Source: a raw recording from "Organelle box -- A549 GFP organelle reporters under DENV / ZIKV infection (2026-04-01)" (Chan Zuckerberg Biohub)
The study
Live human lung adenocarcinoma cells (A549), each well carrying one GFP-tagged organelle marker (SEC61B, TOMM20, EEA1 or CLTA), were imaged in 3D every 6 h on a spinning-disk confocal, in uninfected, Dengue-virus and Zika-virus wells.

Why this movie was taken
It is one of 18 Dengue fields with the CLTA marker (wells D3, D4; this one is D3), collected alongside 17 Zika and 17 uninfected fields for comparison; it was not chosen for what it shows. Left panel: GFP-CLTA, a marker for clathrin-coated vesicles, as a maximum projection that may not span the whole cell depth, gamma 0.7, brightest parts may saturate. Right panel: label-free phase of the same field, one plane. Scale 0.352 µm per pixel. Only 4 frames, at 0, 6, 12 and 18 h after the first; filming began a few hours after virus was added, exact delay and dose not given. No channel reports which cells are infected. Cells can move, divide or detach unseen between frames; there is no added correction for bleaching, drift or focus. Fields of one well may overlap and are not independent replicates.

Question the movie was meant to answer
In a well given Dengue virus, do the distribution and brightness of GFP-CLTA, and the shape and number of the cells, change or stay the same over 18 h, and does any change differ from uninfected wells?

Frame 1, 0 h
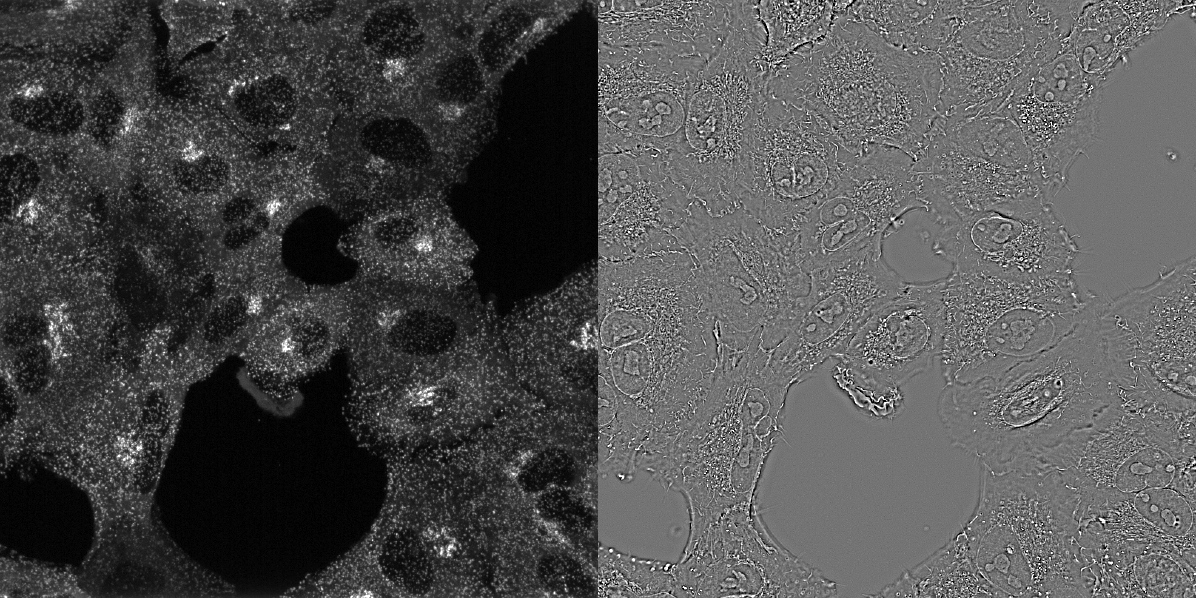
These A549 cells are running ordinary clathrin traffic, with no obvious virus damage yet. GFP-CLTA labels clathrin light chain A, part of the three-legged units that assemble into cages around budding membrane. At the plasma membrane, coats gather receptors and cargo, pinch inward and shed within about a minute in other cells, so the fine dots scattered across each cell are probably coated pits and vesicles, all replaced many times between frames. The bright cluster beside most nuclei is probably clathrin on the trans-Golgi network and nearby endosomes, and the haze between dots is unassembled cytosolic protein. Nuclei exclude the label; dots over them probably lie on membrane above or below.

Dengue meets this system twice: in other work it often enters by clathrin-mediated endocytosis, and new virions, assembled at the ER, mature through the Golgi. Filming began hours after virus addition, so much of the first entry has probably passed, and the movie probes later remodelling.

The cells form a flat, spread sheet with open gaps, and phase shows intact nuclei with nucleoli. One cell bordering the large gap pushes out a thick, curled rim holding diffuse label but few dots, probably a membrane ruffle. Cells differ in brightness, but nothing identifies which are infected.

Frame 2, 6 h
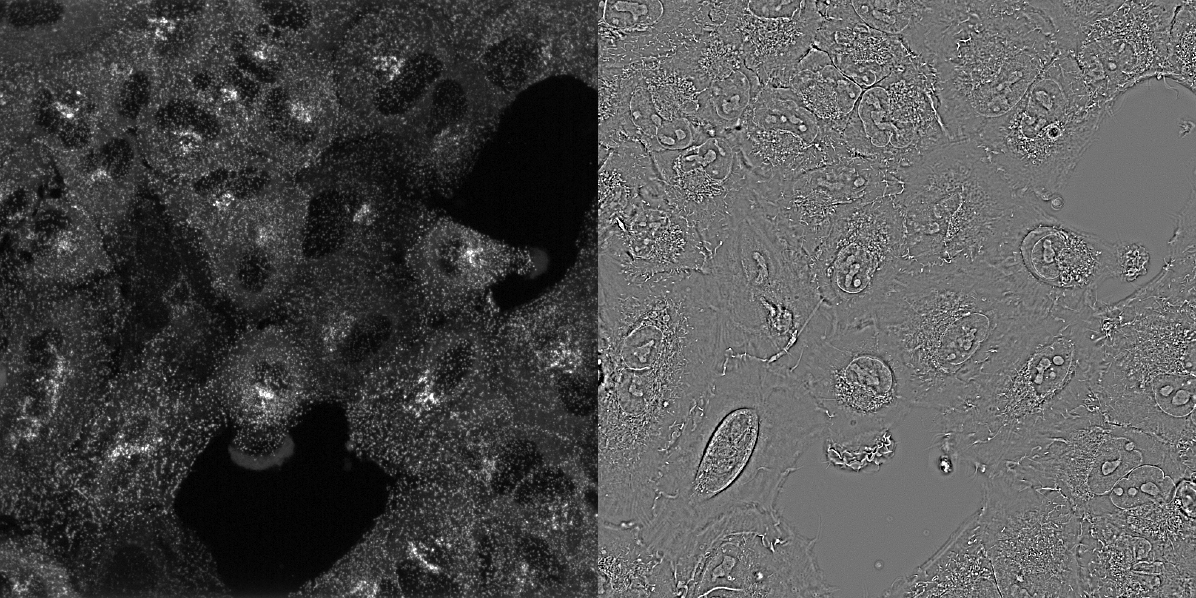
The sheet is closing its gaps by cell spreading and migration, and clathrin traffic carries on. The small hole in mid-sheet and the gap at the lower left are now covered, the two large gaps have shrunk, and open area has fallen from about 22% to 13% of the field. What is probably the same ruffling cell has advanced into the lower gap with its dot-poor rim still in front, which supports the ruffle reading. Its juxtanuclear clathrin cluster now lies between nucleus and rim, as the Golgi often does in other migrating cells. Its neighbour by the other gap is more compact and extends a similar blunt, ruffled tip.

Dots remain abundant and most nuclei keep a cluster, though several clusters look looser or more elongated, within the variety seen at 0 h. Nuclei are more crowded at upper left, through division or immigration. One cell holds a sharply outlined, granular oval some 35 µm long. A bright, compact GFP-CLTA cluster crosses it and no spindle-like signal appears, so this is probably a tall mound of nucleus and perinuclear cytoplasm with the trans-Golgi over it, rather than a cell entering mitosis, when the Golgi usually disperses. Nothing here is specific to Dengue: cells in uninfected wells close gaps over the same interval too.

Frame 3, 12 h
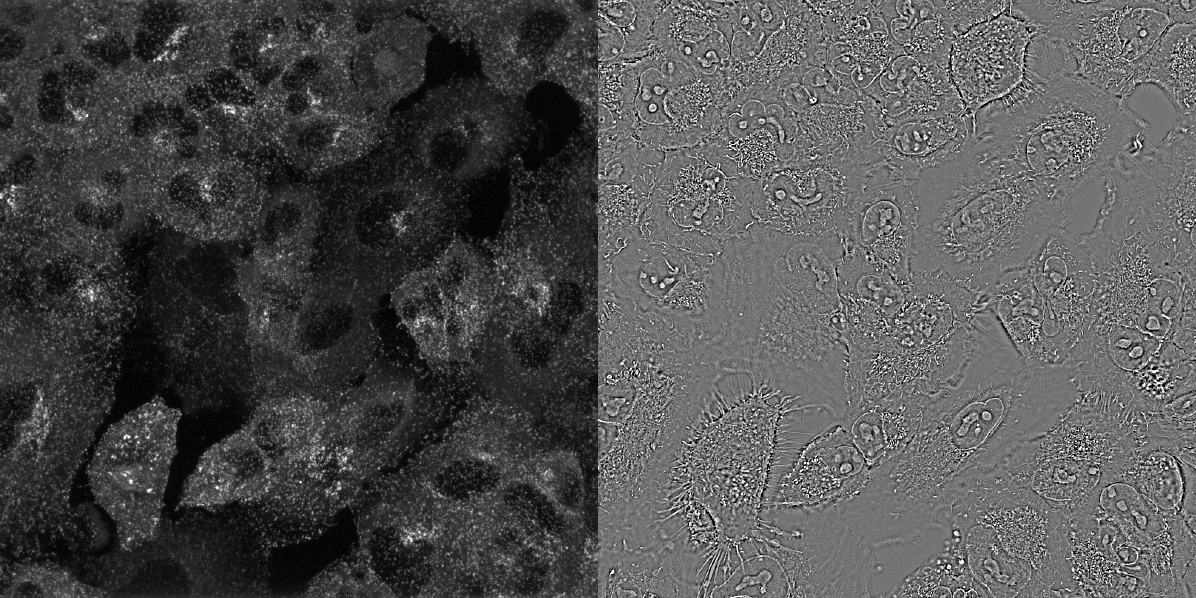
Two cells are dividing, and their clathrin has partly moved from coats to the mitotic spindle. Near the top, a contracted cell with short retraction fibres has lost its juxtanuclear cluster and holds a hazy central disc of GFP-CLTA about 8 µm across, roughly 1.5 times brighter than the cytoplasm around it. At lower left, a brighter contracted cell, trailing long fibres left attached where its edge withdrew, holds a lens-shaped GFP-CLTA body about 15 by 9 µm among scattered large spots. Neither shows a nuclear outline. In HeLa cells GFP-tagged CLTA also marks the spindle, where clathrin works with TACC3 and ch-TOG and its removal delays mitosis (PMC7875487). The two bodies are therefore probably spindles, the first perhaps seen nearly end-on and the second from the side, in cells past nuclear envelope breakdown. Chromosomes are unlabelled, so the exact stage is uncertain.

Elsewhere cells have crowded into the two large gaps, leaving narrow openings, some freed by the contracting lower cell. Two compact cells beside the former lower gap could be daughters of an earlier division, though none was seen.

In the crowded upper part, several nuclei are now lobed or indented around a dense granular perinuclear mass. Flaviviruses can gather ER into perinuclear replication compartments (PMC10754076), but crowding or ordinary organelle packing could also do this. Dots persist, while several juxtanuclear clusters look dimmer or looser, possibly from trans-Golgi and endosome rearrangement, or from focus or bleaching. Infected cells are not marked, so none of this can be assigned to Dengue.

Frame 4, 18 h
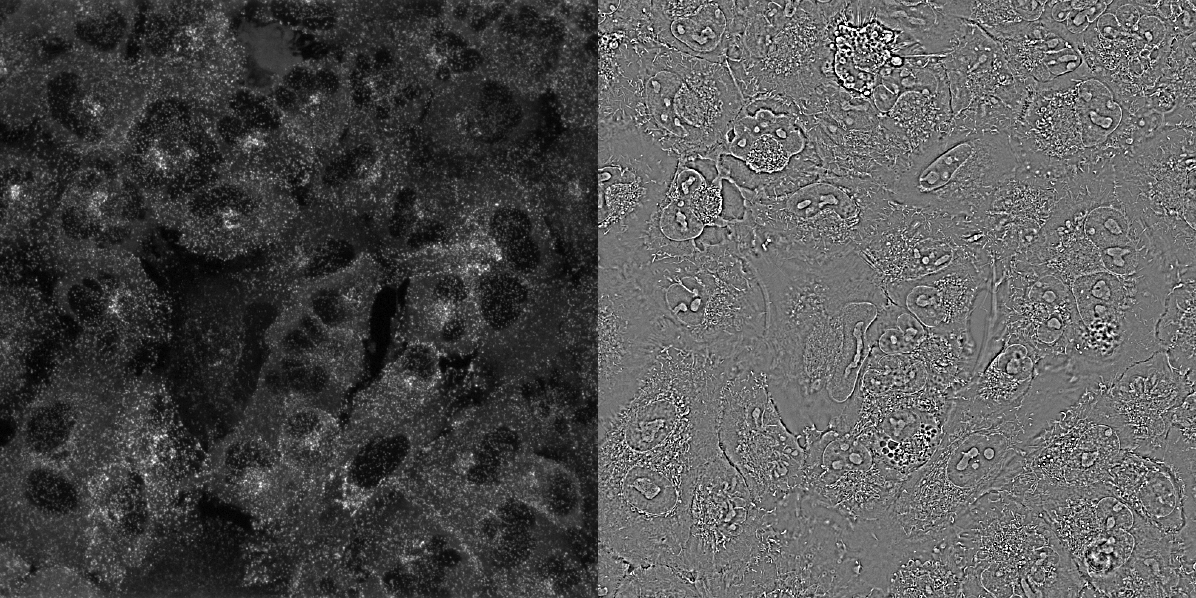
Most of the sheet still runs clathrin traffic at 18 h, but at least one cell is probably dying. Near the top, a compact, bubbly body in phase holds hazy GFP-CLTA with almost no dots, as if its coats had dispersed or lay outside the imaged depth. It lies about 40 µm from where the upper mitotic cell stood at 12 h, and spread, interphase cells now occupy that place. The body could be that cell or a daughter after a failed division, but a neighbour that died is at least as likely.

The bright mitotic cell is gone from the lower left; spread, dotted cells with dark nuclei fill its place. Completed division and re-spreading fit best, since mitosis takes about an hour, though neither was seen.

Elsewhere, the upper right gaps are nearly covered and a narrow slit remains mid-sheet, leaving about 2% of the field open. Several nuclei in the upper half are crescent-shaped or lobed around dense granular masses, more strikingly than at 12 h. These could be perinuclear ER gathered by infection, or crowded normal organelles. Several cells hold clumps of round bodies, perhaps vacuoles, lipid droplets or engulfed debris. Many juxtanuclear clusters persist, so clathrin has not left the trans-Golgi region across the field. Comparable dying or bubbly cells appear by 18 h in two other Dengue fields and not in three uninfected fields, which is suggestive, but the fields are few and infected cells are not marked.

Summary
Clathrin assembles into short-lived coats that carry cargo inward from the plasma membrane and outward from the trans-Golgi network. GFP-CLTA shows both probable pools: scattered fine dots and a juxtanuclear cluster. Because coats usually turn over within minutes, 6 h intervals show their standing distribution, not individual events.

At 0 h, A549 cells formed a flat sheet around large gaps. By 6 h they had covered the smaller gaps, and a ruffled cell had advanced with its clathrin cluster between nucleus and leading rim. At 12 h cells had filled most of the remaining space, and two had contracted for mitosis, with GFP-CLTA on what are probably their spindles. By 18 h about 2% of the field was open, spread cells occupied both mitotic sites, and one bubbly, dot-poor body was probably dying. Several nuclei had become lobed around granular perinuclear masses. Most cells kept abundant dots, and many kept clusters, although some looked looser or dimmer.

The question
The movie answers for this field, and comparison with three uninfected and two other Dengue fields answers only tentatively for infection. Clathrin's basic arrangement, dots plus juxtanuclear clusters, persists from 0 to 18 h, with dot density falling by less than 10%. Mean GFP-CLTA in cells falls about 14% here, 21 to 22% in the other Dengue fields and 3 to 17% in uninfected ones. Cluster contrast falls about 20% here and 10 to 22% in uninfected fields. These ranges overlap, and bleaching, focus and cell thickness could contribute, so no Dengue effect on clathrin is shown. Gap closing also occurs in uninfected wells. Nuclei look more numerous, but migration, division and field shift were not separated. Bubbly or dying cells by 18 h are the clearest difference: coarse phase texture covers about 700 to 2,600 µm² in the three Dengue fields and about 70 to 100 µm² in the uninfected ones. Few wells, different fields, focus and unmarked infection leave this suggestive, not proven.

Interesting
First, the two contracted cells at 12 h hold GFP-CLTA in a central disc and a lens, the probable spindles. In HeLa cells clathrin helps stabilise spindle microtubules (PMC7875487), so the marker reports division as well as traffic. I am fairly sure of this; tubulin and DNA labels would confirm it.

Second, the ruffled rim at 0 and 6 h holds diffuse GFP-CLTA but few dots. Dense actin may exclude coats there, or the rim may lie partly outside the projection. Similar rims appear in uninfected wells, so this is probably not viral. Fast TIRF imaging with actin and AP-2 markers would test it.

Third, at 18 h several cells contain clumps of round bodies, and several nuclei are lobed around granular masses. The bodies could be vacuoles, lipid droplets or engulfed debris; the masses could be the perinuclear ER that flaviviruses gather (PMC10754076) or crowded organelles. I am moderately sure both increase, unsure what they are. ER, lipid and LAMP1 stains, scored against Dengue antigen in infected and uninfected wells, would help.

Fourth, a broad, thin cell in mid-sheet, apparently followed through all frames, has a dim signal and sparse dots. It may express little GFP-CLTA, or its thinness may reduce the projected signal. Total clathrin staining with a volume marker would separate these.

